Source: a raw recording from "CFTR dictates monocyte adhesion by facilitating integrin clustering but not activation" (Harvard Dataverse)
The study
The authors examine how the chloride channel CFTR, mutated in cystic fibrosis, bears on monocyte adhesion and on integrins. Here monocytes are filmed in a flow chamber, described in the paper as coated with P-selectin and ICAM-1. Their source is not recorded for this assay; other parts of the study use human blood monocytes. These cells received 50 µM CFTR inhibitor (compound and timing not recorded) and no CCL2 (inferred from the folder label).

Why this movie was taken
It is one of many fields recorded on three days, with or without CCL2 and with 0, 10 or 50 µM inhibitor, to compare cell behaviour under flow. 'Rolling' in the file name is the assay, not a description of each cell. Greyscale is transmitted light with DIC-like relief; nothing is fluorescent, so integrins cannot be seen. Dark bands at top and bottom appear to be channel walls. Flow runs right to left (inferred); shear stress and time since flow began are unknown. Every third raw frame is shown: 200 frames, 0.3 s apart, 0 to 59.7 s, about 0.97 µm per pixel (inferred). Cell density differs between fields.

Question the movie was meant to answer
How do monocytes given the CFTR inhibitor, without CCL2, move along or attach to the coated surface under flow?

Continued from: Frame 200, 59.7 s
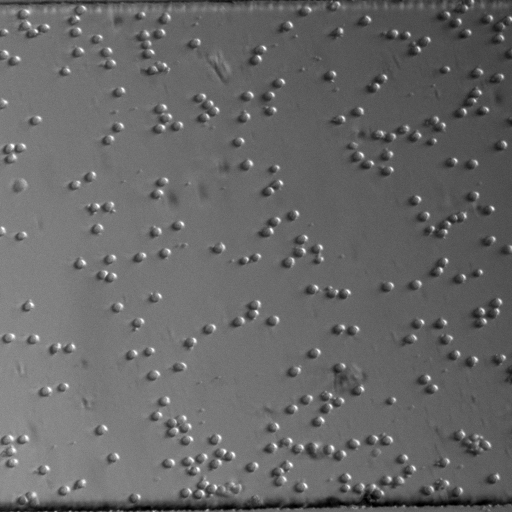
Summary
Monocytes were held to the wall under flow by bonds that form and break quickly, probably P-selectin–PSGL-1, while integrin–ICAM-1 could support firmer holding. From 0 to 59.7 s most rolled downstream at about 1 to 5 µm/s, with a median near 2.6, and stayed round. Bonds often failed: a string of four lost three cells between 9.0 and 9.6 s. Cells that slipped could be caught again, with a probable 110 µm hop at 15.0–15.6 s and hops of about 35 and 22 µm at 23.1–23.7 and 45.6–46.2 s that ended against bare wall. Groups formed and dispersed behind slow rollers (17–19.5, 27–28.5 and 56.7–59.7 s), so most clusters were loose. A textured patch slowed cells without arresting them. Fixed cells were rare: the elongated cell, the mid-field cell, the anchored former pair member and one in the upper right half held throughout, among nearly 300 in view. Two other nearly still cells gave way and rolled, one from about 34 s and one from about 53 s.

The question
The movie answers this partly. Monocytes given the inhibitor without CCL2 mainly roll slowly, detach and often reattach. Firm holding is rare and spreading is not seen. Rolling is clear from 0 to 6.9 s and again at 53.7–59.7 s. Hops are clear at 23.1–23.7 and 45.6–46.2 s. The fixed cells are seen by comparing 0, 16.5, 28.5, 44.4 and 59.7 s. Neither the rolling speed nor the share of nearly still cells shifted toward arrest within the minute. For comparison, in one untreated field of the same day without CCL2 most cells also rolled slowly (median near 2 µm/s), whereas in one field with CCL2 and no inhibitor most cells stood still. Single fields of unequal cell density cannot assign the small difference between treated and untreated cells to CFTR. Integrin activity, shear stress and inhibitor timing are unknown, and bonds cannot be seen.

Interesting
A few cells stay fixed for a minute, unspread, while neighbours strike or slide past them. They may have integrins already partly active, more selectin ligand, or local wall defects. In neutrophils, P-selectin contact alone can activate β2 integrins within about a minute [PMC9692129]. That the cells hold is near certain; why is open. Two others that held for tens of seconds and then rolled show that near-arrest can be reversible. Blocking β2 integrins, or omitting ICAM-1, should release held cells if integrins hold them.

Detached cells are often recaptured within about half a second, some touching no visible neighbour. Residual tethers or flow near the wall may keep them close to P-selectin; in neutrophils rolling on P-selectin, a broken tether makes the cell jump forward [PMC4928115]. I am fairly sure of short hops, less sure of cell identity in the long one. Faster imaging with sparse labelled cells, and varied P-selectin density, would test this.

Groups slip together, then pack behind slow cells. Collisions, disturbed local flow or brief L-selectin–PSGL-1 contacts could each explain it; a chamber-wide flow pulse is less likely, since other cells keep rolling normally. I am confident of the behaviour, not the cause. L-selectin blockade, diluted cells and tracer beads could separate these.

